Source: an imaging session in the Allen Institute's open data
# VIP interneurons that are suppressed by each flash yet signal which picture is repeating

When a mouse watches a picture flash on and off, the VIP interneurons of its visual cortex are known for being active in the gaps, and most active when a flash fails to arrive. That makes them look like cells that care about timing and little about content. In this mouse they also carried the content. Most were briefly suppressed by each flash, yet nearly every one settled at an average level of activity that depended on which picture was repeating. The level took about four seconds to build, lasted through the grey gaps, and mattered about as much as the rhythm of the flashes itself.

The better-known response to a missing flash rode on top of these levels and largely ignored the picture. It was also unevenly spread: strong in primary visual cortex, and weak in a medial visual area whose VIP cells preferred a film to a blank screen.

## The circuit and the experiment

VIP cells, named for the vasoactive intestinal peptide they make, are inhibitory neurons concentrated in the upper cortical layers. Other work has shown that they mainly inhibit somatostatin (SST) interneurons, which inhibit pyramidal cells and also inhibit the VIP cells in return. Active VIP cells can therefore release pyramidal cells from inhibition. Running excites VIP cells, and high-contrast patterns tend to suppress them (Dipoppa et al., 2018, Neuron; Millman et al., 2020, eLife). Experience matters too. New pictures drive them, whereas familiar pictures suppress them and leave them ramping up between flashes (Garrett et al., 2020, eLife).

Here 70 VIP cells were imaged at once in one adult female mouse, between 169 and 277 µm deep. There were 23 in primary visual cortex (V1), 23 in the lateromedial area (LM), 12 in the anterolateral area (AL) and 12 in the anteromedial area (AM). The calcium indicator GCaMP6f reported their activity about 11 times a second. Activity is given as ΔF/F, the percentage by which a cell's fluorescence exceeds its quiet baseline in the surrounding minutes.

The mouse had been trained to lick when a picture changed, but on this day it only watched, with no spout and no reward. It had met these eight natural pictures in just one earlier session. Each flash lasted a quarter of a second and was followed by half a second of grey. A picture typically repeated 12 times before another replaced it. The hour held 346 changes and 190 omitted flashes. Five minutes of grey came before and after, and ten showings of a 30-second film ended the session.

The mouse ran for 97% of the picture hour, at a median of 40 cm/s, and covered about 1.6 km in the session. What follows describes the cortex of a running animal.

## Each picture sets its own pattern of activity

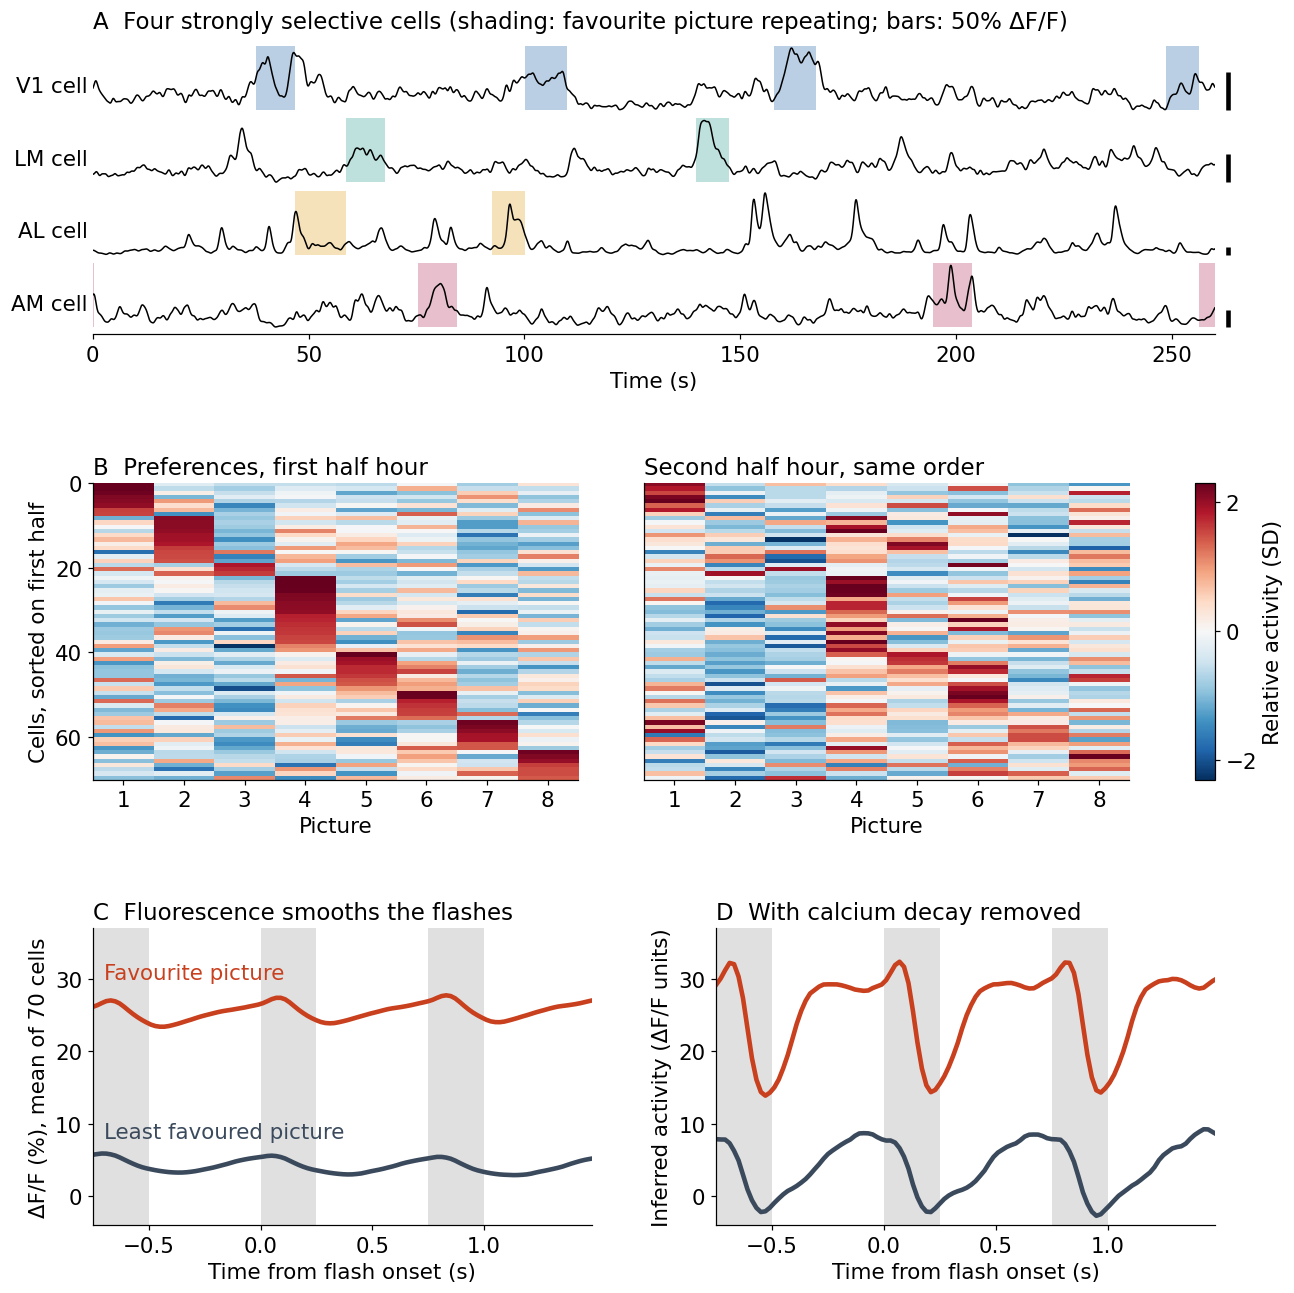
Although the pictures were only in their second session, the cells already responded in the manner described for familiar ones. Each flash lowered activity in 46 of the 70 cells and raised it in only 9. In V1, fluorescence turned down within about 0.1 s of flash onset, reached its trough at 0.36 s and climbed again through the gap.

The identity of the picture significantly affected 64 of the 70 cells. Cells averaged 24% ΔF/F while their favourite picture was repeating and 5% during their least favoured one, with the ranking taken from separate trials (panel C; grey bands mark flashes). The median cell differed by 14 percentage points. Even the favourite picture usually caused a dip as it appeared, in 47 cells.

In fluorescence the ripple from the flashes looks small, about 3 points in the median cell. But the calcium signal takes about half a second to decay, which smooths fast swings away. With that decay removed, the ripple was about 12 points, close to the effect of the picture. Each flash of the favourite briefly cut the cells' average activity by about half (panel D).

Single cells were erratic (panel A). The picture explained a median of 15% of a cell's variation from one run of repeats to the next. But every picture was some cell's favourite, and cells in the same area had only weakly similar preferences, with a mean correlation of 0.17. From a picture's fourth flash onward, the cells together identified it from a single flash cycle 85% of the time, against 12.5% by chance. Each area alone managed 46–56%. Counting the earlier flashes too, the whole population scored 76%.

The population was as informative at the end of the grey gap (80%) as during the flash (79%). Lingering calcium accounts for some of this. However, fluorescence was rising during the gap, and the activity inferred from it late in the gap was several times higher after the favourite picture than after the least favoured.

Behaviour did not explain the preferences. The mouse did slow for one picture, to 31 cm/s against 37–41 cm/s for the others. Yet running, pupil size, gaze and brain movement together identified the picture only 18% of the time, and 66 cells were selective once these were allowed for. The fine processes around each cell showed similar preferences, but at a tenth of the size or less, too weak to be the source.

A plausible mechanism is that each flash recruits broad, brief inhibition, perhaps from SST cells, together with longer-lasting input from a particular set of picture-selective neurons. A VIP cell would then show its preference most as the inhibition lifts. Neither input was recorded here.

## Preferences last the hour, with some drift

A cell's profile across the eight pictures was similar in the two half hours (panel B above), with a median correlation of 0.76. The population patterns of the first half still identified 77% of settled flashes in the second. The drift was nonetheless real, because randomly interleaved halves agreed better, at 0.86. Thirty-two cells kept exactly the same favourite, against about 40 expected without drift and 10 by chance.

One picture lost most of its hold. Mean activity during picture 2 fell from 17% in the first quarter hour to 5% in the last, while the other seven fell from 15% to 12%. It was the favourite of 11 cells in the first half and 3 in the second. This was also the picture for which the mouse slowed. It may have started out unusually striking and then habituated. That is a guess, and the extra decline was statistically convincing only after allowing for running and pupil size.

## Repetition builds the signal up

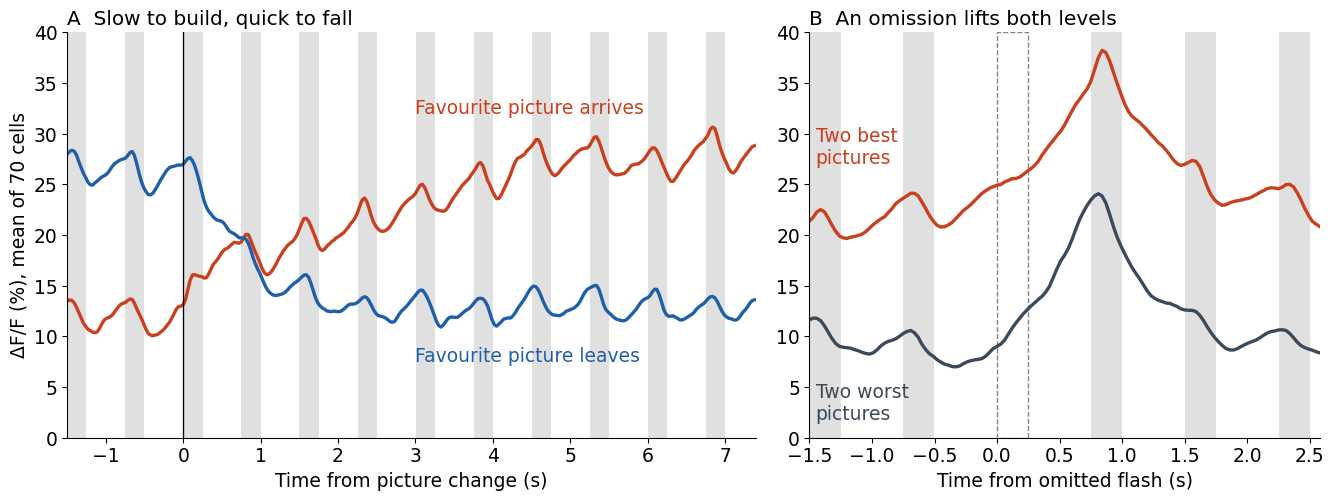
Many visual neurons respond most to a new picture and then fade. The picture signal in these cells did the reverse (panel A). When a cell's favourite arrived, activity took about 3.7 s to complete 80% of its rise. When the favourite left, the same share of the fall took about 1.3 s.

Activity on the seventh to tenth flashes of the favourite was 1.47 times that on the second and third (95% interval 1.35–1.60), and it grew in 61 cells. Inferred firing grew by a similar factor. Part of the growth was recovery from a general dip, since any change of picture left the population about 14% below its settled level on the second to fourth flashes. The dip also slowed the rise and hastened the fall, which without it took about 3 s and 2 s.

The population signal therefore lagged behind the screen, a delay to which lingering calcium adds. During the first flash cycle of a new picture, the cells still indicated the old one 65% of the time. They indicated the new one on 44% of second flashes, 67% of third flashes and 85% of sixth flashes.

The change itself briefly excited 28 cells. These were commoner in the higher areas (23 of 47) than in V1 (5 of 23). The effect was small, averaging 2–3% ΔF/F in each higher area and 0.4% in V1 over about half a second. The excitation in V1 was mainly shorter-lived, since in the first 0.3 s the areas did not clearly differ.

Other work found that VIP cells grow more active over seconds of sustained stimulation while most SST cells weaken (Heintz et al., 2022, Nature Communications). The same seesaw could operate here. A new picture would recruit fresh inhibition, and repetition would wear it down and uncover each VIP cell's preference.

## A missing flash excites the cells whichever picture is missing

An omission stretches the grey gap from 0.5 to 1.25 s. Activity then kept climbing until the next flash cut it off. Omissions excited 44 cells and lowered activity in 6.

If a cell were predicting a particular picture, it should respond most when its favourite fails to appear. It did not (panel B above; the dashed box marks the missing flash). Across all cells, the rise averaged 8.5 points after a cell's two best pictures and 12 points after its two worst. Only 7 of the 44 excited cells had a rise that depended detectably on the picture.

The picture preference weakened as the blank went on, but did not vanish. With calcium decay removed, a cell's two best pictures led its two worst by about 19 points just before the flash was due, and by roughly half that at the end of the blank. The picture could still be read from fluorescence at that point on 47% of omissions, helped by leftover calcium. The cells seem to hold a trace of the picture for a second or more, enough to bridge an ordinary gap.

The shared rise fits reports that VIP omission responses to familiar pictures are not picture-specific (Najafi et al., 2025, iScience). The same authors describe the VIP population as carrying no information about the preceding picture, which was not so here. The relative newness of these pictures may be the reason, but so may the way activity is measured. The picture signal lies mostly in changes lasting seconds, and when these are filtered out, as is standard for these recordings, identification of a repeating picture falls from 85% to 39%.

## V1 cells favour a blank screen, and AM cells do not

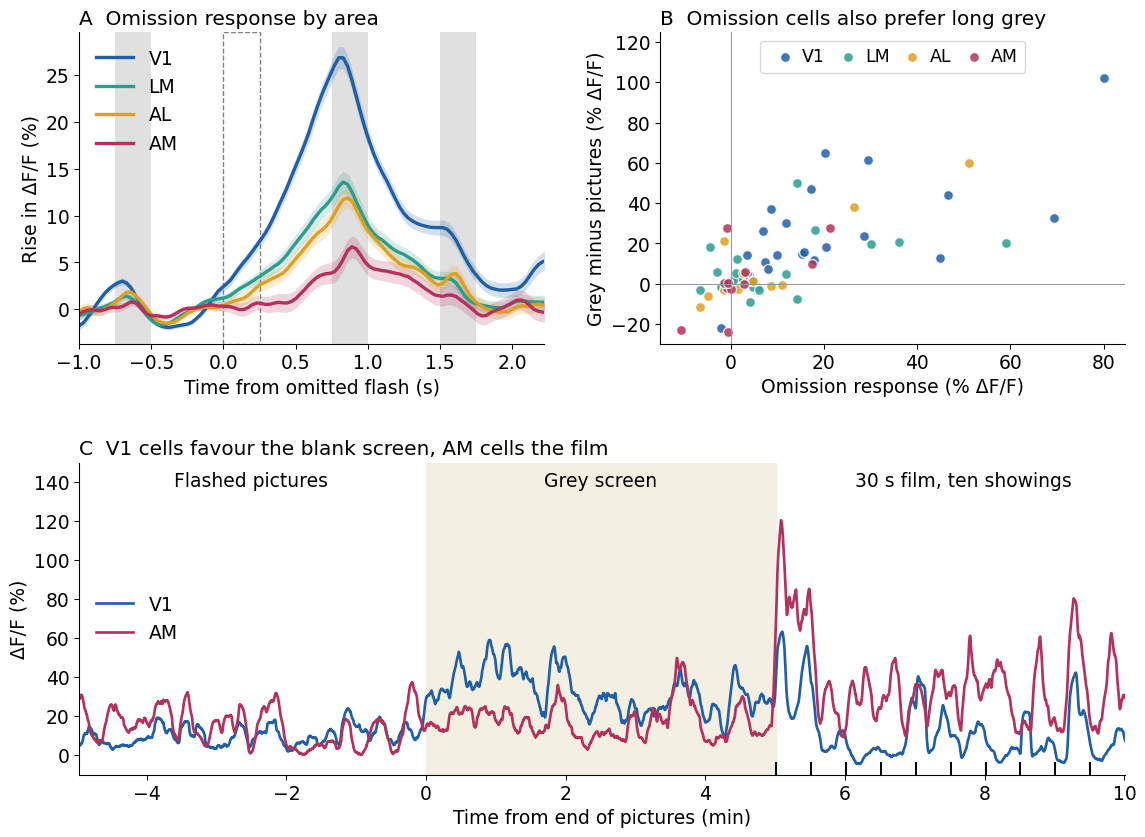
The omission response differed sharply among areas (panel A). Measured over the last quarter second of the blank, it averaged 20% ΔF/F in V1, 9% in LM, 8% in AL and 2.5% in AM. It was significant in 20 of 23 V1 cells, 14 of 23 in LM, 6 of 12 in AL and 4 of 12 in AM. Area was not the only influence, since the two fields imaged in AL averaged −3% and 15%. The V1 response was just as large when running speed held steady. AM cells were neither blind nor silent, since 11 of the 12 distinguished the pictures.

The cells that responded to omissions were largely those that stayed active on a long grey screen, when no flash could reasonably be expected (panel B). The two measures had a rank correlation of 0.69 across cells, and the relation was positive within each area. After the last picture, V1 activity rose from 10% to an average of 34% over the five minutes of grey, although the mouse kept running. It returned to about 10% once the film had begun to repeat. AM cells went from about 15% to 16% and then to 32% (panel C). The mouse paused for about a third of these later showings. Counting only the time it ran, the repeating film beat the grey screen in 10 of 12 AM cells, but in only 3 of 23 V1 cells.

The simplest reading is that the pictures hold V1's VIP cells down, and that an omission gives them time to escape. Electrical recordings in this task support that view, as visual cortical firing ramps through an omission with no break at the expected time (Nitzan and Buzsáki, 2025, Science Advances). In AM, visual input seems to tip the balance towards exciting VIP cells.

The V1 omission response grew from 12% in the first five minutes to 21% afterwards. Exposure may strengthen the rebound, but the early figure rests on 17 omissions during which the mouse also ran more slowly.

## Deeper V1 cells recover sooner

Each cell climbed out of suppression at its own pace. Most omission-excited cells reached half their peak between 0.7 and 1.1 s after the last picture vanished, and a cell's timing was repeatable across separate sets of omissions (correlation 0.77).

In V1 the pace depended on depth. Six such cells at 277 µm reached half height at a median of 0.71 s, and fourteen at 193 µm took 1.03 s. The deeper field therefore rose about three times as much during an ordinary gap, 8.5 points against 2.6, although the two fields had almost the same omission response. Deeper cells followed the rhythm of the flashes, while shallower cells stayed fairly flat until a gap ran long.

A cell that looks like an omission detector may thus be one whose recovery is slower than the usual gap. The depth difference could reflect VIP subtypes, but it rests on one field at each depth, and LM showed no such difference.

## Fresh starts excite the cells more than speed does

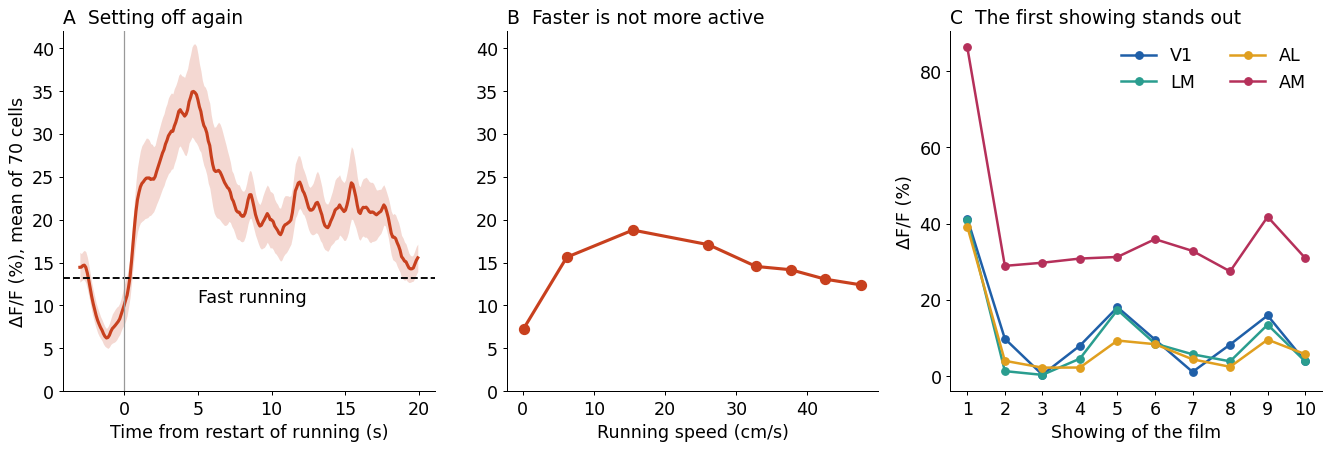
VIP cells are known as running cells, and 57 of these were more active during running than at rest. But faster running did not make them more active still (panel B). They averaged 7% ΔF/F in the scant minute of rest, 19% at 10–20 cm/s and 12% above 45 cm/s. Over the hour, 25 cells were significantly anticorrelated with speed and only 7 positively correlated. Pupil size, an index of arousal, was the more consistent partner once its slow widening over the hour was set aside. It correlated positively with 49 cells, though weakly (median 0.13 across all cells).

Much of the peak at low speed came from setting off again (panel A). In the 11 restarts after a stop, activity reached 27% over the next one to four seconds. That is twice the level of fast running, at about half the speed, and the pupil widened by about 5%. The surge appeared in 56 cells and in their inferred firing. Away from stops, slow and fast running differed little, 15% against 12%.

The first showing of the film brought a larger surge (panel C). The cells averaged 49% during it and 9% during the second showing, and 69 of the 70 dropped. Even V1, which favoured grey over the later showings, was strongly active. Running speed was similar in the two showings (38 and 34 cm/s) and pupil size was nearly identical, so the arousal visible in the eye does not explain it. The film began only once, so the surge cannot be assigned to its content, to its motion or simply to the end of a long blank.

Both surges were shared by most cells, which suggests a broadcast input. Acetylcholine and feedback from other cortical areas are candidates, but neither was measured.

## What the circuit may be doing

In this one mouse, VIP activity combined three things: a level set by the picture of the last few seconds, a dip at each flash followed by a climb while the screen stayed blank, and a widespread surge when running resumed or the film began. The area differences come from two small fields per area and need confirming in other animals.

The first of these is the least expected. If VIP cells with different preferences inhibit different SST cells, each repeating picture would set up its own pattern of disinhibition, in place as the next flash arrives. Such a pattern could give the cortex a short-lived record of what it has been seeing, against which a change would stand out. That function is speculation. The session shows that the pattern of VIP activity exists, and that it appears without reward while the animal only watches and runs.

